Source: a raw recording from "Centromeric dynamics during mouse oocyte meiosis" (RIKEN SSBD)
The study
The dataset holds confocal time-lapses of mouse oocytes concerning SUMO, PIAS ligases, Sgo2 and PP2A at centromeres, and centromeric cohesion.

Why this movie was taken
It is one of several recordings of oocytes expressing a dominant-negative PIAS tethered to kinetochores through a Rec8 fragment and CENP-C. Here the fragment is, by its name, non-cleavable (mNeonGreen-PIAS(dn)-Rec8f(nc)-CENP-C; "mut" in the file name fits this); companion movies use a fragment that is, by its name, cleavable. Left panel: fluorescence, maximum projection of 10 planes 2.6 µm apart; green is mNeonGreen on the fusion, magenta is H2B-mCherry (chromosomes). Right panel: transmitted light, middle plane only. Field 30 µm, 0.119 µm per pixel; 147 frames about 6.02 min apart, 0 to 879 min. The meiotic stage at the first frame is not recorded and no treatment time is given. Two frames are missing and black. Jumps of the whole field are probably the microscope re-centring. Images are smoothed, gamma 0.8, with one fixed contrast per channel, so a weak channel may show mostly background; bleaching is uncorrected. Depth is lost in the projection.
Question the movie was meant to answer (inferred from the record): how do the chromosomes behave over time in an oocyte expressing this non-cleavable fusion, and where and when is the fusion's signal seen?

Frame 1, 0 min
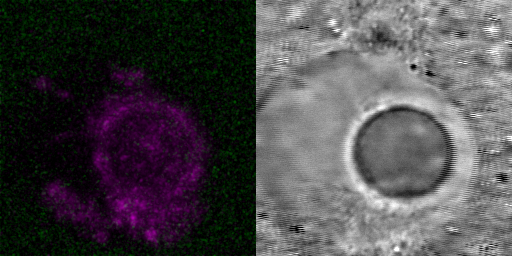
This mouse oocyte is still in prophase I, with its nucleus (the germinal vesicle) intact: in transmitted light a smooth nucleus about 25 µm across holds one large, dense nucleolus of roughly 11 µm. One frame cannot tell whether it is still arrested or already released and about to resume meiosis. H2B-mCherry shows uncondensed chromatin wrapped around the nucleolus, with further clumps elsewhere in the nucleus, some probably along the envelope. The ring resembles the surrounded-nucleolus configuration that, in other work, marks oocytes competent to resume meiosis.

Normally, the envelope then breaks down, bivalents condense and a spindle aligns them. At anaphase I, separase cuts Rec8 cohesin on chromosome arms and homologues part, while Sgo2-PP2A protects centromeric Rec8, so sister chromatids stay paired until meiosis II.

The experiment asks whether SUMO ligation by PIAS at centromeres contributes to this control. CENP-C should bring dominant-negative PIAS to kinetochores. The linker should resist separase, keeping the inhibitor there after anaphase I, whereas a cleavable linker should release it; the oocyte's own Rec8 remains cleavable.

No centromeric mNeonGreen foci rise above noise yet. The faint speckle is weaker over the nucleus than the cytoplasm, which could be autofluorescence or a little untargeted fusion, so kinetochore loading is not yet demonstrated.

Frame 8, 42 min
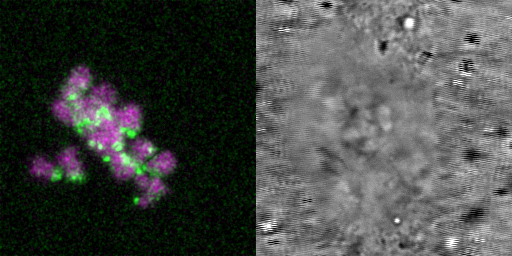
The oocyte has resumed meiosis: its nuclear envelope broke down between 12 and 18 min, so it was probably already released from arrest at 0 min. At 12 min the nucleolus and nuclear outline were still present, with chromatin drawn into separate clumps around and below the nucleolus. By 18 min both structures were gone, and the diffuse H2B-mCherry had collapsed into bright chromosomes, the largest clump probably marking where the nucleolus dissolved. In other work, Cdk1-cyclin B drives this by phosphorylating lamins, nucleolar proteins and condensin.

The fusion loaded in the same gap: faint mNeonGreen foci are on the chromosomes at 18 min and strong by 24-30 min, as expected for CENP-C targeting to kinetochores. Such abrupt loading suggests that a cytoplasmic pool, previously kept out of the nucleus, reached its binding sites, though rising synthesis could contribute.

Since then the bivalents have compacted into more distinct lumps, most in an elongated cluster with a small group apart. The fusion also casts a haze over the chromatin, strongest at 42 min. This looks like early prometaphase; without a spindle label the cluster cannot be called a metaphase plate.

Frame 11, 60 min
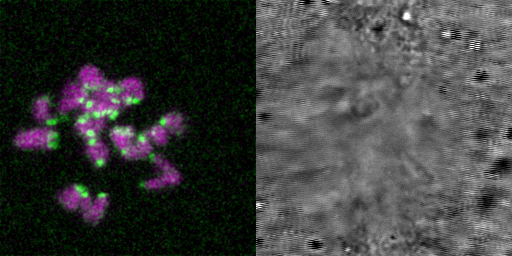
The bivalents are coming apart from one another as prometaphase proceeds. The elongated cluster loosens by 48 min, and by 60 min several bivalents lie apart around its edge, so individual arms can be followed. One V-shaped chromosome carries a fusion focus near each tip by 54 min, as expected of a mouse bivalent: near-terminal centromeres, with homologues probably still joined by a chiasma. This scattering is therefore not homologue separation.

The fusion now forms compact foci, many at chromosome ends, with less mNeonGreen haze over the chromatin. Condensation and spreading probably resolve crowded kinetochores; continued CENP-C-directed loading may add to this.

Many outlying chromosomes hold their kinetochores toward the group and their arms outward. In other work, early spindle microtubules and arm-bound chromokinesins arrange mouse oocyte bivalents this way around a central microtubule mass. That is a guess here, since microtubules are unlabelled and transmitted light shows only a granule-poor region with no clear spindle outline.

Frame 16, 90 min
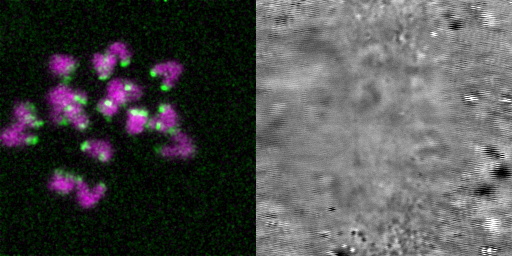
The bivalents keep dispersing through prometaphase until most stand alone. One leaves the lower end of the main cluster by 72 min, the cluster has split into two clumps by 84 min, and by 90 min the chromosomes spread over a wide area with clear gaps. Fewer bodies are visible than the 20 bivalents expected, so some must still overlap in projection. Individual bivalents also look shorter and rounder, probably from continued condensin-driven compaction, although foreshortening as they turn contributes.

The kinetochores-inward, arms-outward arrangement now holds around much of the periphery, strengthening my guess of a central microtubule mass with arms pushed outward. In other work, mouse bivalents spread over such a mass before forming a prometaphase belt; no belt is evident here. Many bivalents, such as the horseshoe at one edge, hold both centromere ends on the same inward side, so they are probably not yet bi-oriented.

The fusion stays in compact foci at chromosome ends, without clear gain or loss, and homologues remain paired.

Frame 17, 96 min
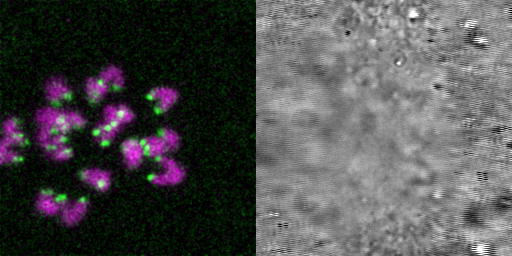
The bivalents turn and bend within prometaphase rather than spreading further. Apart from a shared shift of the whole group, neighbours keep roughly their spacing, and no belt or plate has formed. The clearest change is at one edge, where a poorly resolved bivalent now shows as an open U, with a fusion focus at each tip and both tips facing the group. It joins the horseshoe in the kinetochores-inward arrangement, so probably neither is bi-oriented. Unstable microtubule contacts and pushing on the arms could cause such turning, but microtubules are not labelled.

In the central bivalents, two main foci give way to a row of several, probably because turning separates overlapping kinetochores. Conversely, the bright pair on a neighbouring compact bivalent dims to a faint haze. With planes 2.6 µm apart, movement in depth explains this more simply than fusion loss, since other kinetochores keep bright foci.

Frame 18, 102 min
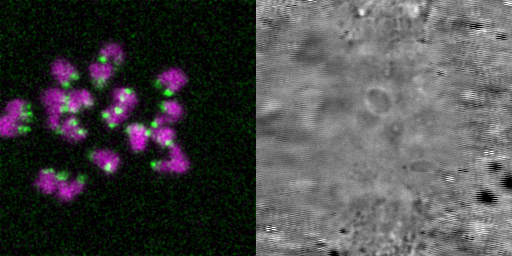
The oocyte remains in prometaphase, with its bivalents turning locally while the group keeps its overall layout; apart from a shared shift, neighbours hold roughly their positions and no belt or plate has formed. The clearest change is among the crowded bivalents on one side, where a merged mass opens into a curved upper bivalent and a rounder body below. The curved one carries a fusion focus near each end, both on the side facing the group, as in the earlier U and horseshoe, so it too is probably not yet bi-oriented. A focus on the rounder body lies so close to the horseshoe's upper arm that its owner is uncertain.

The open U now looks compact, and the central row of foci has rearranged, both probably from rotation and bending under unstable microtubule or motor forces. Homologues show no sign of parting. The fusion stays in kinetochore-like foci; some brighten and others blur, which movement in depth explains better than turnover.

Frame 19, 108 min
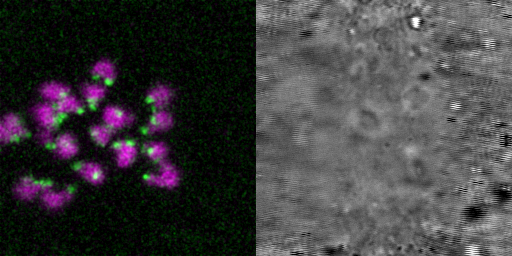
The oocyte stays in prometaphase, with its bivalents still turning on the spot and more kinetochores swinging toward the group's interior. The bivalent just below the centre now carries two sharp fusion foci side by side on its inward face, and on a compact bivalent at the edge the brightest focus moves from the outer to the inward side. Both centromere ends facing one way suggests neither is yet bi-oriented.

The central body separates into two lobes, barely linked. The five foci it carried earlier exceed the four sister kinetochores of one bivalent, so these are probably two neighbours drawing apart, not parting homologues; my earlier "central row" then spanned both. Their foci dim, probably through rotation or movement in depth, since other foci stay bright.

Allowing for a shared shift, upper and lower bivalents approach each other by roughly 1 µm. This could be early gathering or group tilt; no belt or plate is visible.

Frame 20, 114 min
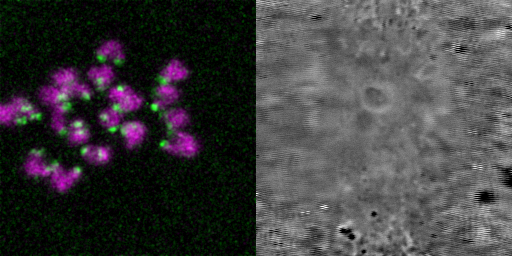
The oocyte stays in prometaphase, its bivalents rotating while the group as a whole slowly flattens. Chromosomes and transmitted-light features shift together, so that part is movement of the whole cell or stage. Beyond it, the right-hand column of bivalents moves roughly 1 µm relative to the rest, slightly away from the centre. The outermost upper and lower bivalents keep their distance over this interval, but the spread across the group has fallen from about 19 µm at 84-90 min to 16 µm while its length has held near 24 µm. A slow gathering toward a belt therefore remains possible, although tilting of the group could look the same; no plate has formed.

The two central lobes are now more distinct bodies. Each has fusion foci of its own, though the one where they meet could belong to either, which supports two neighbouring bivalents rather than separating homologues. Their foci brighten again while the sharp pair on the bivalent just below fades to haze, as expected if kinetochores turn or change depth rather than lose the fusion.

At the periphery, the top bivalent and a lower V-shaped one show two foci each, both facing the group. These are probably still not bi-oriented, with unstable microtubule contacts a likely cause of the turning.

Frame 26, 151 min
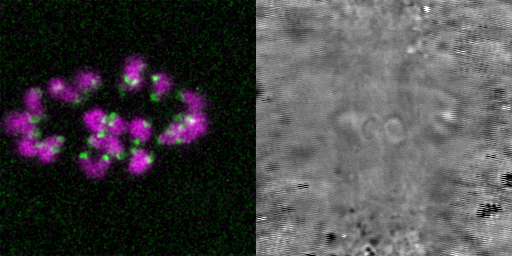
The bivalents keep moving through prometaphase and by 151 min form an open, elongated ring around a central cluster, still with no plate. Until 144 min they reshuffle gradually: two central bivalents join the right-hand column by 132-138 min, and that side curves into an arc. The closed ring then appears within one interval. Meanwhile the group has narrowed from about 16 to under 14 µm across, at a length near 25 µm. Bivalents moving over the surface of an unlabelled microtubule mass would do this, the central ones lying above or below it, although some tilting of the group probably contributes to so sudden a change.

The layout could be an early prometaphase belt seen obliquely: in other mouse oocytes, chromosomes move along the surface of a spherical spindle to the rim of the future equator and form such a belt before the spindle elongates (PMC12457643). One projection cannot decide.

Many ring bivalents still hold fusion foci inward, including the V-shaped one at the lower edge with a focus at each tip. Bi-orientation is probably incomplete, homologues show no clear parting, and the fusion stays in kinetochore-like foci.

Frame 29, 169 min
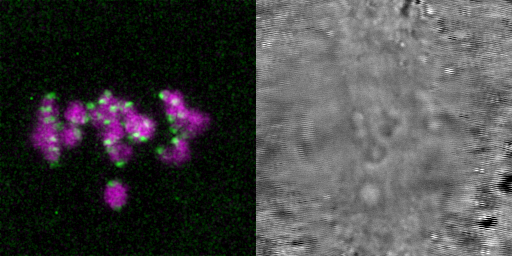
The bivalents leave their open ring and gather into a flat band, with one left outside. The ring still stands at 157 min but breaks by 163 min. By 169 min most chromosomes form three clumps in a band about 9 µm deep, down from about 14 µm, and about 21 µm long, slightly shorter than before. This continues the flattening of the group and fits a prometaphase belt now seen nearly edge-on, at the equator of a spindle not yet elongated; tilting of the belt relative to the viewer probably helps.

Some bivalents now hold fusion foci at opposite ends, across the band: the central oval one at 157 min, and the lowest band member at 169 min. That would fit homologous kinetochores starting to bi-orient, though crowding makes ownership of some foci uncertain. The outlier's bright focus points away from the band at 163 min, but by 169 min it has one facing the band and a fainter one opposite, so its attachments are probably still changing.

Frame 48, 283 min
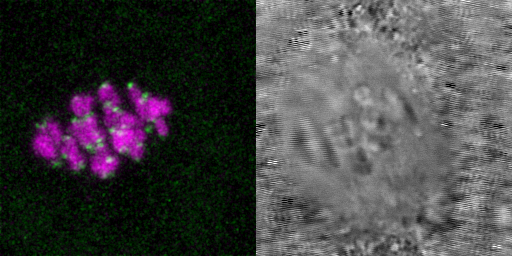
The spindle probably elongates into a bipolar shape during this interval: the bivalents are stretched along a shared axis and then congress into a compact, plate-like group by 283 min. From 175 min the flat band opens out across its depth, and by 187-199 min many bivalents are elongated and parallel, nearly at right angles to the earlier band, several with fusion foci at or near opposite ends. That fits bi-orientation, with spindle fibres pulling homologous kinetochores apart against chiasmata and arm cohesion. In other mouse oocytes, elongation of the spindle stretches homologues in this way from a prometaphase belt (PMC12457643), and a stable bipolar shape takes 3.4 ± 1.3 h after envelope breakdown (PMC7253481); the stretching here comes about 3 h after it.

One bivalent lies beyond the group throughout, and by about 211 min another strays beyond the opposite side, so the chromosomes span about 22 µm along this axis at 199-223 min. Both have joined by 247 min, and the group shortens to about 13 µm by 265 min and 12 µm by 283 min, now tilted. In transmitted light a granule-poor oval surrounds the chromosomes, probably the spindle region.

Alignment looks incomplete, and homologues remain joined, with no anaphase. The fusion stays in kinetochore-like foci, which have faded gradually over the interval; bleaching, turnover or loss could explain this.

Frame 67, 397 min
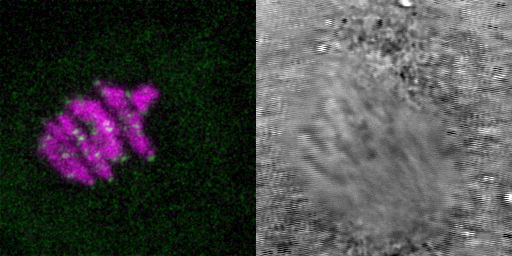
The bivalents are being pulled into parallel alignment on the meiosis I spindle, and the oocyte now looks like late prometaphase or metaphase I, about 6.3 h after envelope breakdown. At 301-337 min elongated bivalents stand side by side but staggered, some nearer one pole; by 361-379 min they form parallel columns, which tilt together, probably as the spindle turns. Several keep fusion foci at their poleward ends, as expected for bi-orientation under tension. The longest columns (about 10 µm) carry internal foci too, so they are probably overlapping or end-to-end bivalents rather than one stretched pair.

By 397 min fine streaks parallel to the columns run beyond the chromosomes in transmitted light, strengthening the spindle reading. Along this axis the group still spans roughly 10-11 µm, so alignment remains loose. One body at the edge juts sideways, perhaps with its arms outward.

Homologues show no parting into two sets. Fusion foci persist, though fainter at 397 min; bleaching or focus could explain this.

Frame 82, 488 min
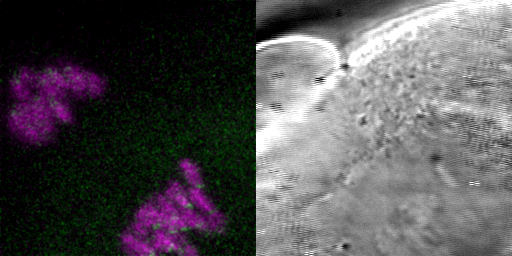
The oocyte has completed metaphase I and gone through anaphase I, parting its homologues into two sets. Up to 476 min the bivalents tighten into a narrower plate, about 10 µm deep along the spindle, with fusion foci along both poleward edges, as expected for bi-orientation, though one round body stays at the plate's end. Spindle streaks become clear and the cortex comes into view beyond one pole. At 482 min, about 7.8 h after envelope breakdown, the plate has thickened to roughly 12.5 µm, its two rows of fusion foci lie farther apart and dark gaps open between chromosomes, so anaphase I has probably just begun.

By 488 min two sets lie at least 20 µm apart centre to centre along that former spindle axis, with no obvious lagging chromatin. One overlaps a membrane-bounded bulge, probably the first polar body forming. Separase has thus probably cut the oocyte's own arm Rec8; the fusion did not prevent this.

Faint fusion signal remains on both sets, blurrier on the outer one, probably from depth. Sister pairing cannot be judged. The foci have faded gradually, and just before anaphase stand at roughly 40% of their early prometaphase brightness; bleaching or turnover is more likely than focus alone, and separase cannot be the cause before anaphase.

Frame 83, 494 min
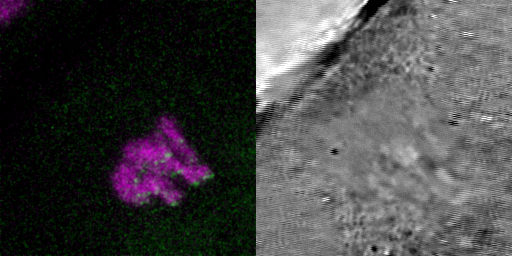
The oocyte is in late anaphase I, with homologue sets still moving apart as the first polar body pinches off. The chromatin-free gap widens from about 13 to at least 19 µm in projection, more than a shared shift explains, though tilt could contribute. The outer set is now almost out of view. Spindle elongation and outward movement of the polar body probably drive this. A continuous dark boundary lies between the sets, where the bulge met the oocyte, but closure of the cytokinetic ring cannot be confirmed.

The retained set shows its kinetochores leading: fusion foci line its side away from the polar body, and rod-like arms trail toward it, as expected for chromosomes pulled toward the inner pole. The foci are sharper than at 488 min, probably from better focus. Their persistence after homologue separation fits a separase-resistant linker, but needs the cleavable companion for comparison. Close sister pairs cannot be resolved here, so centromeric cohesion remains untested.

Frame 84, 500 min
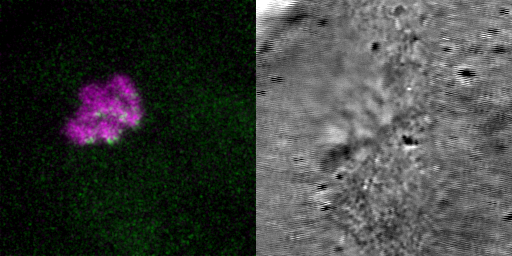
The retained homologue set is gathering into a tighter mass as anaphase I gives way to probable telophase I. It narrows from about 12 by 10 µm to 9 by 8 µm, and the rod that stood apart at 494 min now lies against the others. Chromosomes converging on the inner pole, with trailing arms drawn in, would do this, though rotation of the set could contribute to the smaller outline. H2B-mCherry stays dense, so there is no sign of decondensation; in other work, oocytes pass to meiosis II without rebuilding a nucleus.

The set and the oocyte boundary shift together, mostly a whole-field move, but the set also seems about 3 µm nearer the boundary. Spindle elongation has therefore probably slowed or stopped, although tilt could mimic this and the outer set is out of view.

Fusion foci persist on the inner edge, with another row within the mass, so kinetochore retention continues. Sister pairing remains unresolved.

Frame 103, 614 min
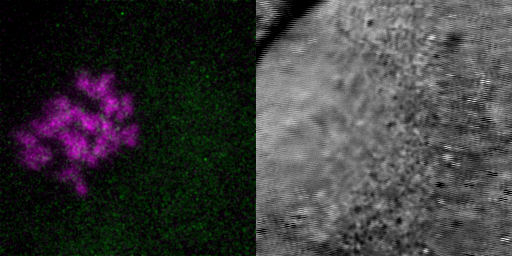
The oocyte passes from telophase I toward meiosis II: the retained homologues first pack tightly, then unravel and scatter, probably as a second spindle assembles. They form a dense bar of about 9 by 5 µm by 536-548 min, perhaps partly seen edge-on, and show no sign of a rebuilt nucleus. From 554 min the mass loosens, drawn out to about 14 µm by 566 min, and it breaks into separate bodies by 590-596 min; at 614 min it is still scattered, with no plate.

New microtubules capturing and pushing chromosomes in prometaphase II would explain this. Premature loss of centromeric cohesion could also scatter sisters, and is what the experiment must exclude. Crowding prevents deciding between 20 sister pairs and up to 40 single chromatids; V-shaped bodies at 614 min suggest, but do not prove, paired sisters.

While the chromatin is compact it carries a diffuse mNeonGreen haze, strongest near 542 min and back to its earlier level by about 584 min. It rises about fourfold while H2B-mCherry rises less than twofold, so packing alone does not explain it; the fusion probably binds chromatin more broadly at the exit from meiosis I. Fusion foci are seen within the mass until about 572 min, then fade to weak specks. Loss, bleaching or focus could contribute, especially as H2B-mCherry also dims.

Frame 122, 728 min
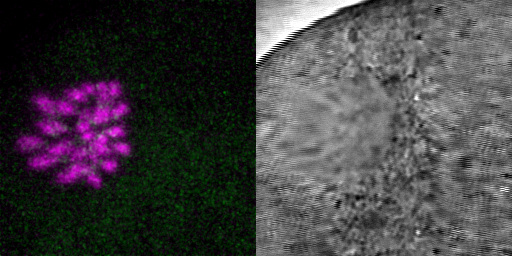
The oocyte is organising its chromosomes for meiosis II. The irregular scatter becomes a rounded array by 632 min, and from 674 min distinct bodies form a rosette about 13 µm across. Many outer ones point radially, with weak fusion foci toward their inner ends, clearest at 692-710 min. Kinetochores held by a second spindle, with arms pushed outward, would explain this. It could be a prometaphase II belt or a loose metaphase II plate seen near end-on. The granule-poor zone sharpens into a rounded domain, probably the spindle region, though its streaks may partly be chromosomes.

At 692 min roughly 20 bodies can be counted, nearer the 20 expected of paired sisters than 40 single chromatids. This weakens wholesale premature sister separation, but overlap could hide some singles. No anaphase II is visible.

The clearer H2B-mCherry and returning foci suggest focus contributed to the earlier dimming; some fusion persists, although bleaching or partial loss remains possible.

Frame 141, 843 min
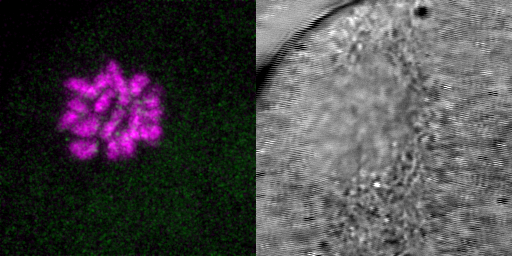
The oocyte maintains its meiosis II array without anaphase II, nearly six hours after homologue separation. The chromosomes keep reshuffling inside a rosette that stays about 12-13 µm across, centred in the granule-poor domain beneath the cortex. One chromosome stands apart at the edge at 747-765 min but is back with the group by 783 min, so the array apparently still captures or realigns strays. A spindle viewed near end-on fits this best, with metaphase II arrest the likely state; in other work, Emi2 holds that arrest by restraining APC/C. Slow prometaphase II remains possible.

The array still resolves into roughly 20 bodies at 807-825 min, and no lasting scatter develops. Wholesale loss of sister pairing therefore looks less likely, although overlap, especially in the crowded array at 843 min, could hide a few single chromatids.

Faint fusion foci remain among the chromosomes, mainly toward the interior. Some fusion therefore probably persists at kinetochores, but the signal is too near background to judge how much was lost or bleached.

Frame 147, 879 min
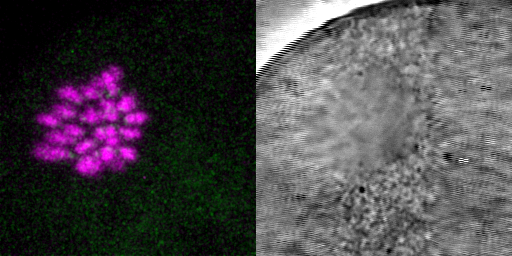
The oocyte ends the recording still holding its meiosis II chromosomes in one array, without anaphase II about 6.5 h after homologue separation. Metaphase II arrest remains the likeliest state, with a loose array still possible. The crowding at 843 min resolves: chromosomes turn and space out, and by 861-873 min those on one side lie as roughly parallel rods pointing outward. The array widens only slightly, from about 12 to 13-14 µm, and its centre shifts about 2.5 µm relative to the granule-poor domain. Spindle tilt or rolling beneath the cortex would explain both.

At 879 min roughly 20-21 bodies are visible, again nearer 20 sister pairs than 40 single chromatids. Centromeric cohesion is therefore probably largely kept, though overlap could hide a few singles and sister centromeres are not resolved.

Weak fusion signal persists between chromosomes, often at inner ends, consistent with residual kinetochore retention. Whether PIAS inhibition matters, and whether the non-cleavable linker retains more fusion, needs the cleavable and control oocytes.

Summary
The oocyte resumed meiosis at the start and ended with one meiosis II chromosome array. Its nuclear envelope broke down between 12 and 18 min, chromatin condensed into bivalents, and the fusion appeared as kinetochore-like foci. Bivalents scattered by 90 min, often with foci inward and arms outward, probably around unlabelled microtubules. The group then flattened gradually into a belt-like band by 169 min. From 187-199 min bivalents were stretched across that band with foci at opposite ends, fitting spindle elongation and bi-orientation against arm cohesion, and they congressed by 283 min.

Homologues began to part at about 482 min, after an intact plate at 476 min, and lay in two sets at 488 min, probably as separase cut endogenous arm Rec8; one set entered a likely polar body. The retained set condensed into a bar by 536 min without a visible nucleus, scattered by 596 min, and formed a rosette from 674 min. No anaphase II followed by 879 min, so metaphase II arrest is likely. Known protection of centromeric Rec8 by Sgo2-PP2A would keep sisters paired; the roughly 20 bodies are compatible with that.

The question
The movie answers this partly. Chromosome behaviour is clear through anaphase I: bivalents align, homologues separate (482-488 min), and the retained set gathers into an array. The fusion is undetectable as foci at 0-12 min, loads by 18 min, is brightest in early prometaphase I, fades gradually to about 40% by 440-476 min, and remains on the retained set's inner edge after anaphase I (494, 500 min). It is weak in meiosis II (692-710, 879 min), so its late retention is less certain. About 20 bodies at 879 min argue against wholesale sister separation, but sister centromeres are unresolved. In three companions with the cleavable linker the foci fade through meiosis I too, and weak foci can still be seen in meiosis II in at least one of the two that divide. These few recordings therefore do not show that the non-cleavable linker retains more fusion, and an effect of PIAS inhibition needs oocytes without the inhibitor.

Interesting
First, the fusion loads within 6 min of intact-nucleus imaging, so envelope breakdown may admit a cytoplasmic pool. In five companions that break down at different times, foci also appear only around breakdown, which favours entry over a rise in synthesis that happened to coincide. I am confident of the timing, less of the cause. Blocking translation just before breakdown, or adding a nuclear import signal, would separate the two.

Second, fusion foci are much weaker in meiosis II than in meiosis I, although H2B-mCherry is bright at 879 min. Most of the fall comes before anaphase I, and a cleavable companion that stays in metaphase I fades too, so separase is not needed for it. Bleaching, turnover or degradation could be responsible. Reduced-exposure imaging, FRAP and measurements against a stable kinetochore marker would help.

Third, a diffuse fusion signal returns to the compact chromatin in telophase I, peaking near 542 min and gone by about 584 min, and it resembles the haze at 42 min. Companions with either linker show it, so it is not special to the non-cleavable one. The rise is fairly sure; whether PIAS or CENP-C sequences bind chromatin then, or packing exaggerates it, is a guess. Imaging mNeonGreen-CENP-C without PIAS, with finer depth sampling, would test this.

